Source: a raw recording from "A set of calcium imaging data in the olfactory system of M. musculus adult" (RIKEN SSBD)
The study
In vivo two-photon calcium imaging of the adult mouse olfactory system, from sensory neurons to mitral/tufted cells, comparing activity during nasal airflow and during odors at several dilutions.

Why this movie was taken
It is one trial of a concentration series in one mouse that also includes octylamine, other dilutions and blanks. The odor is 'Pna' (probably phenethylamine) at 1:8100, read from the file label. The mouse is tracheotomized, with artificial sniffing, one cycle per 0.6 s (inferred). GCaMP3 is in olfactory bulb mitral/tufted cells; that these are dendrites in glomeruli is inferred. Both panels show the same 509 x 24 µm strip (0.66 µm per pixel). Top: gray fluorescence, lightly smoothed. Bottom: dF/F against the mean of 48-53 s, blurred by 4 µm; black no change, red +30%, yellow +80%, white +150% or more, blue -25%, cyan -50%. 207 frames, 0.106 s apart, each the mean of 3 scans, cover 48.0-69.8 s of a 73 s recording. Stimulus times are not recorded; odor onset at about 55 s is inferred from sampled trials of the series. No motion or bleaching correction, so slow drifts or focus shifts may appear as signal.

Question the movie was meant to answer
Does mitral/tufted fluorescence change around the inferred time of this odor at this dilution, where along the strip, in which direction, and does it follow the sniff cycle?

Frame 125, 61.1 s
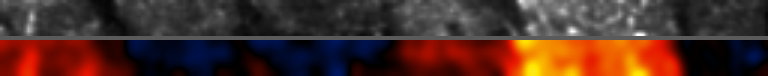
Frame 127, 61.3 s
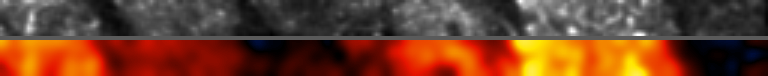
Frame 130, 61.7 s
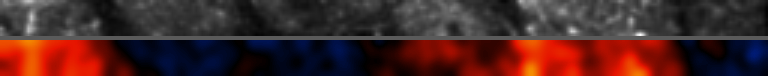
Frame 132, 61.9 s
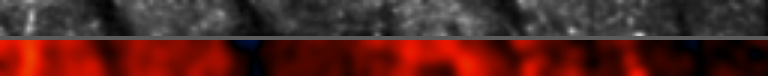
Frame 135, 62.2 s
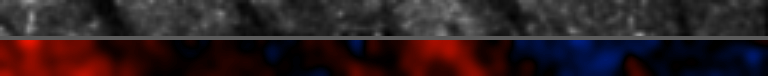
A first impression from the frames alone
A weak, late glomerulus surges just as the strong one loses its drive. Seen: the first rises from about 20% at 61.1 s to 47% at 61.3 s and about 50% at 61.4 s, roughly double its earlier sniff peaks, while the fifth's sniff peak drops from 93% to about 60%. It then fades more slowly than its neighbours. The surge recurs at this time with two stronger odor trials. Inference: release from lateral inhibition, a true off response, or a flow or concentration pulse as the valve closes. The surge begins before the fifth nears baseline, so disinhibition by the fifth would have to act on a partial loss of its drive.

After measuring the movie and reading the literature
One glomerulus flares as odor seems to end
When a roughly six-second odor puff appears to end, one weakly responding spot in a mouse's smell center brightens for about one sniff as its strongly responding neighbor fades, but a smaller flare in the single no-odor trial leaves the cause open.

The tests that would settle the cause (varied odor duration, recorded valve, odor and flow, a clean set of blanks, silencing of the strong glomerulus) do not exist for these files. What follows is an observation in one glomerulus of one mouse, with its cause open.

In the main trial, probable phenethylamine at 1:8100 strongly drives glomerulus 5 and weakly drives glomerulus 1. As glomerulus 5 begins to lose its drive, glomerulus 1 rises from 0.19 to 0.505 dF/F in about 0.3 s. No control window before, during or after the odor gives more than about a fifth of that sniff-to-sniff change, and the other four glomeruli do not change. The rise fills the glomerulus and stops at its edge, without movement, clipping or a broken sniff rhythm. Averaging three scans and blurring by 4 um cannot produce it.

A surge appears in 5 of 5 trials, four odor and one blank, and exceeds the trial's own variation in 4 of 5; the 1:100 trial fails. Where its onset can be set, in 4 of 5, it comes 6.03 to 6.14 s after the first detected response. That suggests stimulus end, which is inferred rather than recorded.

The blank cuts against a purely odor-driven effect. It shows a glomerulus-1 pulse at its own start and end, and only 2 of 4 odor trials clearly exceed it. Yet the blank is contaminated, since other glomeruli respond, and 0 of 4 odor trials show such a pulse at onset, so a simple flow pulse is not secure either.

For inhibition, the evidence is mixed. Across five trials the surge is larger when glomerulus 5 loses more (r about 0.97, post hoc), and in two strong-odor trials suppressed glomeruli also rise. In the main and 1:300 trials glomerulus 5 falls one frame earlier. But in octylamine and the blank glomerulus 1 moves first, and a shared cause, such as a bigger stimulus step, would give the same correlation. A brief concentration rise could also raise glomerulus 1 and lower glomerulus 5, as their dose dependence shows, but suppressed glomeruli do not dip.

Off responses in the bulb are known. The nearest papers I opened report glomerular OFF patterns opposed to ON patterns and rare OFF glomerular regions, with OFF cells whose latency follows odor duration. What remains is narrow: a one-sniff boost of a glomerulus that is already excited. The source paper was not found and may plot it. I hold a delivery event at about 45%, release from inhibition at about 35%, and score the finding low to moderate.

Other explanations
1) Release from odor-recruited inhibition, by glomerulus 5 or more broadly (about 35%). For: surge size follows glomerulus 5 loss across the 5 trials (losses 0.304, 0.247, 0.122, 0.100, 0.072; surges 0.267, 0.221, 0.128, 0.155, 0.125; r about 0.97, rank about 0.9, post hoc), which corrects my first draft's statement that it does not scale; glomerulus 5's fall leads by one 0.1 s frame in Pna8100 and Pna300; in Pna300 and Pna100 (2 of 4 odor trials) glomeruli 2, 3 or 4 also rise. Against: both quantities could share one cause (a stronger stimulus step); in octylamine and blank, glomerulus 1 rises before glomerulus 5 measurably falls (61.12 vs 61.23 s; 61.76 vs 62.18 s); a one-frame lead leaves little time for disinhibition; in Pna8100 and octylamine no other glomerulus rises with it (octylamine glomerulus 2 rises about 1 s later). 2) Rebound or relief of receptor antagonism in sensory neurons (about 12%): inputs were not imaged; cannot be tested. 3) Another circuit or centrifugal off response (about 5%): cannot be tested. 4) Movement, focus, splice, averaging or display artefact (about 3%): each frame averages 3 scans and the map is blurred by 4 um, which smears but cannot create a 0.3 s rise confined to one glomerulus; the 48-69.8 s excerpt includes baseline and recovery; uncorrected detector offset biases amplitudes (and comparisons between glomeruli), not timing; the grey panel gives the same trace.

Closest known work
Nearest: PMC13066794 (opened by passages): mouse mitral/tufted glomerular imaging; OFF patterns anticorrelated with ON, with rebound in suppressed glomeruli. Same: glomerulus-specific post-odor excitation in M/T dendrites. Differs: here a glomerulus already excited gets a one-sniff boost under artificial sniffing. PMC3578271 (opened): OFF responses in 3% of responding juxtaglomerular cells and 2% of 91 responding glomerular regions; OFF latency followed odor duration; rebound firing in 4 of 7 inhibited cells. It ran the duration test missing here, with synthetic dyes rather than output-neuron GCaMP. PMC4219419 (opened by passages): occasional mitral off responses, none in almost 1000 external tufted cell-odor pairs. PMC12236928 (opened by passages): early glomeruli suppress outputs of later ones; supports the inhibition rival; no matching offset result in the passages read. PMC3027679 (not opened, abstract): nasal flow rate modifies rat bulbar odor responses. PMC8059884, PMC8127944, PMC5890244, PMC4672005 (opened by passages): no matching offset surge in those passages. Left as new: only the single-sniff boost of an already excited glomerulus, in one glomerulus of one mouse.

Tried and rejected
Rejected: motion, saturation, repeated frames, changed sniff rhythm. Not consistent: an earlier sniff phase of the surge (seen in main only). My own earlier argument that the surge does not scale with glomerulus 5 loss: overturned by a check. A general flow pulse at every switch: weakened, since 0 of 4 odor trials show it at onset. 'Odor trials always exceed the blank': not shown; octylamine (0.128) equals the blank (0.125) and Pna100 (0.155) differs by less than its own variation, so only 2 of 4 odor trials clearly exceed it. Pna100's largest late jump is at 57.8 s, not at the surge. File 10 could not be opened.

